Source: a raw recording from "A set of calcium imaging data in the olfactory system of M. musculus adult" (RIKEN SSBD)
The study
In vivo two-photon GCaMP imaging at several levels of the adult mouse olfactory system (sensory neuron cell bodies, their axon terminals in glomeruli, mitral/tufted cells), comparing activity during nasal airflow and during odors at several dilutions.

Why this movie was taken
It is one of many recordings in the collection, not chosen for its content, and may be uneventful. A tracheotomized mouse receives artificial sniffing (one cycle per 0.6 s, inferred) and 'Hex' (hexanoic acid or hexanal, 1:100, inferred from the file label) for 12 s. GCaMP3, brighter when calcium rises, is in mitral/tufted cells, inferred to be dendrites in glomeruli. Both panels show the same 286 x 24 µm strip, 0.66 µm per movie pixel. Top: fluorescence, lightly smoothed. Bottom: dF/F against the 48-53 s mean, 4 µm blur; black no change, red +30%, yellow +80%, white +150% or more, blue -25%, cyan -50%. 292 frames, 0.096 s apart, each the mean of 3 scans, cover 48.0-75.9 s of an 81 s recording. Odor onset, about 55 s, is inferred from other trials' signal timing; no stimulus or breathing trace exists. Motion and bleaching are uncorrected; detector offset is not subtracted.

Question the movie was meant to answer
Does mitral/tufted cell fluorescence change around the odor period or with the sniff cycle, and if so where, when and in which direction?

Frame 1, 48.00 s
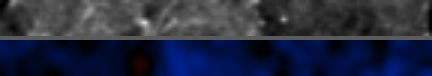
The strip probably crosses several glomeruli of the olfactory bulb, where mitral and tufted cells spread the tufts of their apical dendrites. In the mouse, each glomerulus collects axons from sensory neurons sharing one odorant receptor. Their glutamate depolarizes the tufts, calcium enters through voltage-gated channels and NMDA receptors, and GCaMP3 brightens, while periglomerular and short-axon cells supply inhibition that can lower calcium. Nasal airflow alone can drive sensory neurons, partly through their mechanosensitivity, so artificial sniffing may impose a 0.6 s rhythm even before odor. Hexanal or hexanoic acid, due at about 55 s, will test which tufts are excited, suppressed or left alone.

Resting GCaMP3 fluorescence already outlines the tissue: two broad patches of brighter, fibrous neuropil, probably dendritic tufts, flank a dark gap with a bright process beside it, and dimmer neuropil lies beyond a sharp border. Most of the strip sits slightly below its own pre-odor mean, most clearly in the second bright patch, with only a small spot near the bright process marginally above it. This shared dip may be a low-calcium phase between sniffs, but a single frame cannot separate that from slight tissue movement or noise. No tuft is strongly active.

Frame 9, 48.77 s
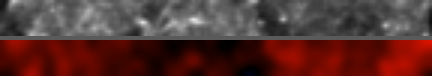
Before odor is due, calcium in the tufts is probably following nasal airflow, with a delay between territories. The first bright neuropil rises slightly by 48.10-48.19 s while the other two regions are still at or below their mean, falls almost 10% below its own mean by 48.58 s, then climbs again to about 12% above by 48.77 s. Its two rises are about 0.6 s apart, matching the inferred sniff cycle, but one repeat cannot establish a rhythm.

The dim neuropil beyond the border makes the same two swings, the first about 0.1 s later: it peaks near 6% at 48.29 s, dips slightly, then rises more strongly, to about 16% on average and 20-25% toward the far end. The second bright patch stays near baseline apart from its brightest process. If these regions are separate glomeruli, different receptor inputs and local inhibition could set their timing and gain.

The main structures hold their positions, so a large sideways shift is unlikely; focus changes with breathing or pulse could still contribute.

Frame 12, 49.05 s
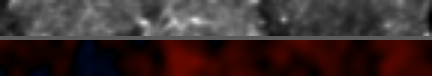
The tufts in the second bright patch now take their turn, so the earlier quiet there looks like a lag rather than a lack of response. GCaMP3 fluorescence around its brightest processes climbs to roughly 15-20% above the mean by 48.86 s, holds through 48.96 s and has partly subsided by 49.05 s. The first neuropil peaks at 48.86 s and fades meanwhile, part of it dipping just below its mean, while the dim neuropil beyond the border also sinks toward baseline.

An offset of about 0.1 s within one inferred sniff could reflect different receptor input, local inhibition or a different mix of mitral and tufted cells, which lock to different phases of odor-free sniffs (PMC7378796); these labels cannot separate them. A uniform brightness flicker would not produce this order, though uneven focus drift could. The fall is brisk but not impossible for GCaMP3, which loses its signal at about 1-5 per second in vitro near room temperature (PMC4630588). Further cycles must show whether the order repeats.

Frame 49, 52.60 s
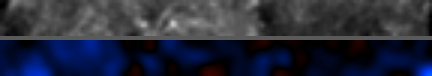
The tufts of the first neuropil are pulsing with almost every inferred sniff before any odor, which fits sensory neurons driven by nasal airflow. Their GCaMP3 signal crests at 49.34, 50.01, 50.69, 51.26, 51.84 and 52.41 s, about 0.6 s apart, swinging from roughly 10% above the mean to 5-10% below; the later crests are weaker. Only a repeated drive at this pace explains so regular a series, although airflow could also move the tissue slightly.

The dim neuropil beyond the border pulses more weakly on a slow decline, from about 10% above its mean at 49.34 s to about 10% below near 52.2 s. The second bright patch is least regular, but its clearer crests tend to follow those of the first neuropil by roughly 0.1 s, so the ordered turns partly survive. Less drive, more local inhibition, bleaching or focus drift could explain the slow decline.

At 52.60 s the tissue slips by about 1.3 µm: one elongated process fades, the small spot beyond the border dims and curved fibers emerge. That frame's patchy dips are therefore poor evidence of suppression.

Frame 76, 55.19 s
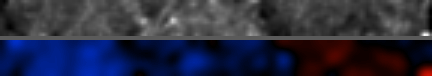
The first neuropil keeps its sniff-paced swings, which fits tufts driven by nasal airflow with calcium falling between sniffs. Its GCaMP3 signal crests at 52.99, 53.66, 54.23 and 54.81 s, with troughs near 10% below the mean at 53.95 and 55.19 s. Larger crests, at 52.99 and 54.23 s, alternate with small ones, so drive or local gain probably varies from sniff to sniff.

The second bright patch joins the 54.33 s rise but stays near baseline during the first neuropil's 53.95 s trough, while the dim neuropil swings only a few percent. Movement complicates the comparison: the strip stays displaced until about 52.8 s, slips again by about 4-5 µm at 53.18-53.27 s, then returns. Even that larger slip leaves the dim neuropil within about 6% of its mean.

Near the expected odor onset the dim neuropil rises to about 9% at 55.00 s but subsides to 3% by 55.19 s. At 55.10 s the small spot fades abruptly and a bright structure appears at the far edge, so the plane has shifted slightly. An airflow swing or this movement explains the weak rise better than odor.

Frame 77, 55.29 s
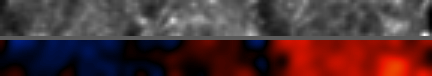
The dim neuropil beyond the border brightens sharply, probably because sensory axons are now driving its mitral/tufted dendrites and calcium is entering. Within 0.1 s its GCaMP3 signal goes from about 3% above the mean to roughly 20-25% above across most of the region, and to about 40% in a patch near the far end, where the neuropil itself looks brighter. The second bright patch rises only slightly, and the first neuropil stays a little below its mean, so a uniform brightness flicker is unlikely.

The main processes and the bright structure at the far edge keep their places between these two moments, so new movement explains this jump less well. The timing fits the inferred odor onset, and the rise already exceeds the 16-17% regional average of the strongest airflow swing so far. The margin is still modest, so only a larger, lasting or repeated rise would firmly favor odor over an ordinary sniff.

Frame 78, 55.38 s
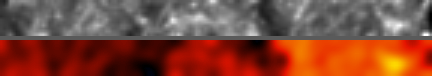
The mitral/tufted dendrites beyond the border are now being driven harder than at any airflow moment so far, which favors odor input over an ordinary sniff. Within 0.1 s their GCaMP3 signal roughly doubles, to about 40-50% above the mean across most of the region, with maxima in the far-end patch and a second spot beside the border. All parts climb together rather than outward from one focus, which fits sensory axons releasing glutamate across a shared tuft field, with calcium still entering faster than it is cleared.

The other two regions now join, more weakly: the second bright patch reaches about 20%, and the first neuropil goes from slightly below its mean to about 14% above. They could be receiving weaker odor input, the airflow-driven part of the sniff, or out-of-focus light. The gap between them stays near baseline and the main processes keep their places, so neither uniform flicker nor sideways movement explains this well. Whether it outlasts one sniff is still unknown.

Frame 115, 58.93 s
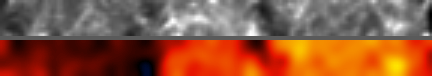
The mitral/tufted dendrites beyond the border are in a sustained response, so odor input is now the best explanation, and every sniff adds a pulse to it. Their GCaMP3 signal climbs to about 85% above the mean by 55.67 s, peaks near 100% at 56.15 s, then crests again at 56.82, 57.40, 57.97 and 58.55 s. Crests decline from 100% to about 75%, and troughs from about 80% to 50%, strongest throughout beside the border and near the far end. Repeated glutamate release probably keeps calcium entering, while receptor adaptation or local inhibition could explain the decline.

The other tufts pulse on the same sniffs. The first neuropil crests at about 38, 50, 40, 33, 36 and 23%, falling to 5% in its last trough. The second bright patch crests between 30 and 45% and reaches about 50% at 58.55 s, when the first neuropil is already weakening. These tufts probably receive different input or inhibition, though a slight focus shift could add to the divergence.

The pulses are about 0.6 s apart in all three regions, matching the inferred sniff.

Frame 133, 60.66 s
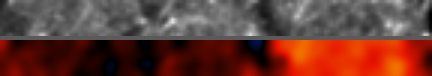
The mitral/tufted dendrites keep a sniff-paced rhythm on top of the sustained odor response. In all three regions, GCaMP3 signal peaks near 59.2, 59.8 and 60.4 s and drops between, about 0.58 s apart, close to the inferred 0.6 s sniff. Beyond the border it crests at about 77, 69 and 62% above the mean, with troughs near 50, 42 and 37%. Each sniff probably brings a glutamate pulse that adds calcium faster than it is cleared.

The slow decline there, and the fall of the second bright patch's crests from about 45 to 31% with a last trough near 10%, is what weakening drive through adaptation or local inhibition would give. The first neuropil pulses between a few percent and nearly 30%.

Rises and falls each last about 0.3 s, and the main processes keep their places. As a share of local light, the swing beyond the border is nearly twice its size before odor, while that of the first neuropil is little changed. A focus wobble shared by the whole strip would not do this, so most of the extra swing is probably calcium.

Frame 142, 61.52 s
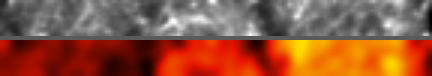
The mitral/tufted dendrites go through another sniff-paced pulse and rise into the next, but the regions do not share them in the same proportions. GCaMP3 signal crests at 60.95 s, bottoms at 61.23 s and is high again by 61.52 s, extending the 0.58 s rhythm. Beyond the border the odor-driven tufts swing from about 60% above the mean down to 30-35%, then return to nearly 60%, with the same two hot spots strongest.

On the second pulse, the second bright patch reaches about 30%, against 23% on the first, and its curved process brightens, while the first neuropil manages only 15% after about 25%. Each region probably has its own receptor input and local inhibition, so gain varies sniff by sniff. That opposite change argues against uniform flicker, though uneven focus remains possible. The rebound in the second patch also means that adaptation alone is not steadily reducing its drive.

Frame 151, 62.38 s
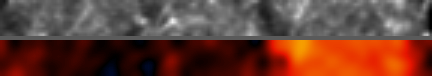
The mitral/tufted dendrites beyond the border keep their odor response, with crests near 63-66% above the mean at 61.62 and 62.19 s and a trough near 41% at 61.81 s; by 62.38 s they are falling again. Their crests are therefore holding for now, and sensory axons probably still release glutamate onto them with each sniff.

The regions again differ in gain: the second bright patch manages only about 18% on the new pulse, down from about 30%, while the first neuropil edges up to about 20%. Sniff-by-sniff differences in input or local inhibition could produce this.

The falls are not too fast for calcium. After each crest the signal drops over 0.2-0.3 s with a time constant of roughly half a second or more, inside the range of GCaMP3, which decays at about 1-5 per second in vitro near room temperature (PMC4630588). At the fall to 62.38 s all three regions lose roughly 10-15% of their light, so a small shared focus change may still add to real calcium modulation, although the processes stay in place.

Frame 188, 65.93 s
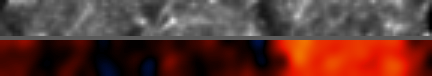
The mitral/tufted dendrites beyond the border still answer every sniff about 11 s after inferred onset. Their GCaMP3 signal crests at about 50, 59, 46, 43, 52 and 49% above the mean between 62.77 and 65.74 s, about 0.6 s apart, and returns to troughs of roughly 22-36%, with the same two hot spots strongest. Both crests and troughs are lower than the 63-66% and 41% reached near 62 s, so the drive is weakening, though unevenly. Continuing glutamate release probably maintains the response, with adaptation or local inhibition limiting it; in mitral cells of other mice, GCaMP3 responses to a constant odor fell to about half their peak by 15 s (PMC5719977).

The other tufts pulse with the same sniffs. The first neuropil swings between about 15% above and 5% below its mean, dipping furthest on its side toward the gap. The second bright patch keeps crests near 15-20% and reaches about 26% at 65.17 s. These dips are brief sniff troughs, so they give no good evidence of sustained inhibition.

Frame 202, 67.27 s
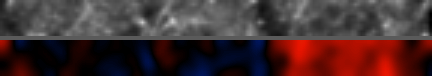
The mitral/tufted dendrites beyond the border still respond as the odor reaches its expected end near 67 s, but more weakly. GCaMP3 signal crests near 43% above the mean at 66.32 s and 42% at 66.99 s, against about 65% around 62 s, and the troughs have also fallen, from about 40% to 20% at 66.70 s. This fall in both crests and troughs supports a gradual run-down, probably through receptor adaptation or local inhibition, with some bleaching possible.

The first neuropil and second bright patch pulse on the same sniffs around baseline, a few percent below at the 66.60-66.70 s trough and about 12% above at 66.9-67.0 s. The territories thus share the timing of the airflow, but only the tufts beyond the border ride on a raised level, as expected if they alone still receive strong odor input.

At 67.27 s the odor-driven tufts reach about 20%, level with the previous trough. Odor may be ending, but only weaker crests to come would separate decay from an ordinary trough.

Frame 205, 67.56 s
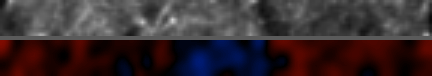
The mitral/tufted dendrites beyond the border are probably losing their odor drive, because the decline continues just when a sniff-paced rebound was due. Their GCaMP3 signal falls steadily from about 20% above the mean to roughly 6% by 67.56 s, and both hot spots fade. This favors decay over one deep trough, with sensory axons probably releasing less glutamate as odor ends, so that calcium clearance outpaces entry. A missing crest is still only one cycle's evidence.

The first neuropil does make its rebound, rising to about 9% at 67.47 s, so the airflow has probably not stopped; what is missing beyond the border is the odor. The second bright patch instead sinks to about 5% below its mean, perhaps through lost odor input or inhibition.

Opposite directions rule out uniform dimming here, and the main processes keep their places, so movement is a poor explanation for the steady decline.

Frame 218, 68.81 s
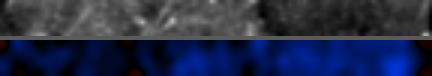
The mitral/tufted dendrites beyond the border have lost their odor response, and their calcium signal now falls below its pre-odor level. GCaMP3 fluorescence there drops from about 6% above the mean to near baseline by 67.95 s, about 9% below by 68.43 s, and 12% below by 68.81 s, nearing 20% near the far end. This supports odor offset over one deep trough: the first neuropil recovers to its mean or slightly above at 68.04 and 68.71 s, but these tufts show no comparable rebound.

Loss of glutamate drive explains the return to baseline. The undershoot probably needs something more, such as lingering inhibition from periglomerular or granule cells, or adapted sensory neurons responding less to airflow. Bleaching could contribute, since the second bright patch also stays about 5-10% below its mean.

The first neuropil's dips at 67.76 and 68.43 s are spaced like sniffs, so airflow is probably still driving it. The tufts beyond the border show only a faint ripple at that pace, which fits sensory neurons left less responsive by the odor and is not what a shared focus wobble would give.

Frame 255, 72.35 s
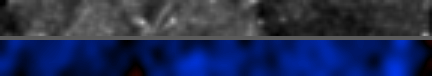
The mitral/tufted dendrites beyond the border stay below their pre-odor calcium signal for another 3.5 s, with no rebound. GCaMP3 fluorescence there holds about 12-16% below the mean, and near 20% toward the far end. With the odor drive gone, lingering inhibition or adapted sensory neurons responding less to airflow could hold it down.

The first neuropil meanwhile still pulses with every inferred sniff, from crests between its mean and 7% below to troughs 11-15% below, about 0.6 s apart; its return near baseline at 71.7 s is one larger crest of this series. Beyond the border the same rhythm survives only as a ripple of about 1.5% of the light to either side, against about 4% before odor. Airflow is therefore probably still reaching the nose, but it moves calcium less in the tufts that answered the odor most. Bleaching lowers brightness without shrinking the share that pulses, so it does not explain that loss.

The second bright patch is also mostly 5-15% below its mean, so bleaching or slow focus drift could still explain part of the shared dimming.

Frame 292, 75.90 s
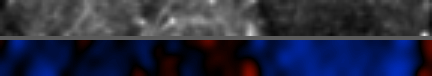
The mitral/tufted dendrites beyond the border remain below their pre-odor calcium signal to the end of the movie, roughly 9 s after the expected odor offset. GCaMP3 fluorescence there stays about 11-16% down, near 20% toward the far end, and still shows only a faint ripple at the sniff pace. Weaker airflow drive or lasting inhibition could maintain this, but local bleaching or focus drift is not excluded as a part of the dimming.

The first neuropil keeps pulsing about every 0.6 s, between roughly 3% and 15% below its mean, so airflow-driven input probably continues. The second bright patch comes within about 2% of its mean at 73.51 and 74.18 s, sinks to 13% below by 75.04 s and rises slightly above it at 75.90 s, so the loss is not uniform, as simple bleaching would make it. Airflow-driven input could lift the second patch, but the tissue drifts by about half a micrometre after 75 s as its curved fibers sharpen, so movement is at least as likely for the last rise.

The strong, sustained odor response beyond the border is the movie's firmest result, and the sniff-paced pulsing is nearly as firm; the cause of the undershoot remains less certain.

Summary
In olfactory bulb glomeruli, sensory axons release glutamate onto mitral/tufted dendrites. Calcium enters and GCaMP3 brightens, while local interneurons can limit the response. The strip probably includes at least two or three such territories.

From 48 to 55 s, the first neuropil pulsed about every 0.6 s, roughly 10% above and below its mean, with weaker, slightly later pulses elsewhere. Brief tissue slips interrupted this at 52.6-52.8 and 53.2-53.3 s. At 55.29-55.38 s, the dim neuropil beyond the sharp border switched on. It peaked near 100% above its mean at 56.15 s and declined to crests of about 42% by 67.0 s, consistent with continued odor input offset by adaptation or inhibition. The first neuropil and second bright patch rose to about 50% and faded. Pulses about 0.6 s apart rode on all three. The signal beyond the border returned to baseline by 67.95 s, then stayed about 10-15% low, near 20% toward the far end, through 75.90 s.

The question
The movie answers yes for both. For odor, fluorescence beyond the border rises from 55.29 s, remains high at 60.66 s, is weaker at 67.27 s and is below its mean by 68.43 s. Three repeat trials of the same odor in this field show the same onset within 0.1 s, peaks of 104-113% and the same offset. Without a stimulus trace or a blank trial, attributing this to odor still rests on timing, size and repetition.

For sniffing, the first neuropil pulses at about 1.67 per second before, during and after odor, and so do all regions during odor, in all four trials. Rises and falls take about 0.3 s, within reach of GCaMP3. Beyond the border the swing is about 4% of local light before odor, 7.5% during and 1.5% after. Shared focus wobble should not change like that, so most of it is probably calcium, with a small movement contribution possible. Sustained odor suppression is not established.

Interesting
First, the neuropil that was dimmest at rest responded most, in all four trials. Low resting calcium could leave more room for a rise, or this glomerulus may simply receive the best-matched receptor input. The response is firm, the cause uncertain. A calcium-insensitive co-label and several odors would separate these.

Second, before odor the first neuropil's pulse led the other two territories by roughly 0.05-0.1 s. During odor the lead shrank to about 0.03 s or less, and it partly returned afterward; all four trials agree. Odor may impose a common timing on glomeruli that airflow drives at different phases. The shift is moderately secure; its cause is a guess. A breathing trace, faster scanning and labelled sensory axons would test it.

Third, the odor-driven dendrites stayed about 10-15% below their pre-odor signal for about 8 s in all four trials, while their sniff-paced swing fell by about half to two thirds. The first neuropil lost less of its swing. Adapted sensory neurons responding less to airflow, or lasting inhibition, would explain both; bleaching alone would not shrink the swing. Confidence is moderate for the effect, low for its cause. Blank trials, a reference dye, sensory axon imaging and local GABA receptor block would help.

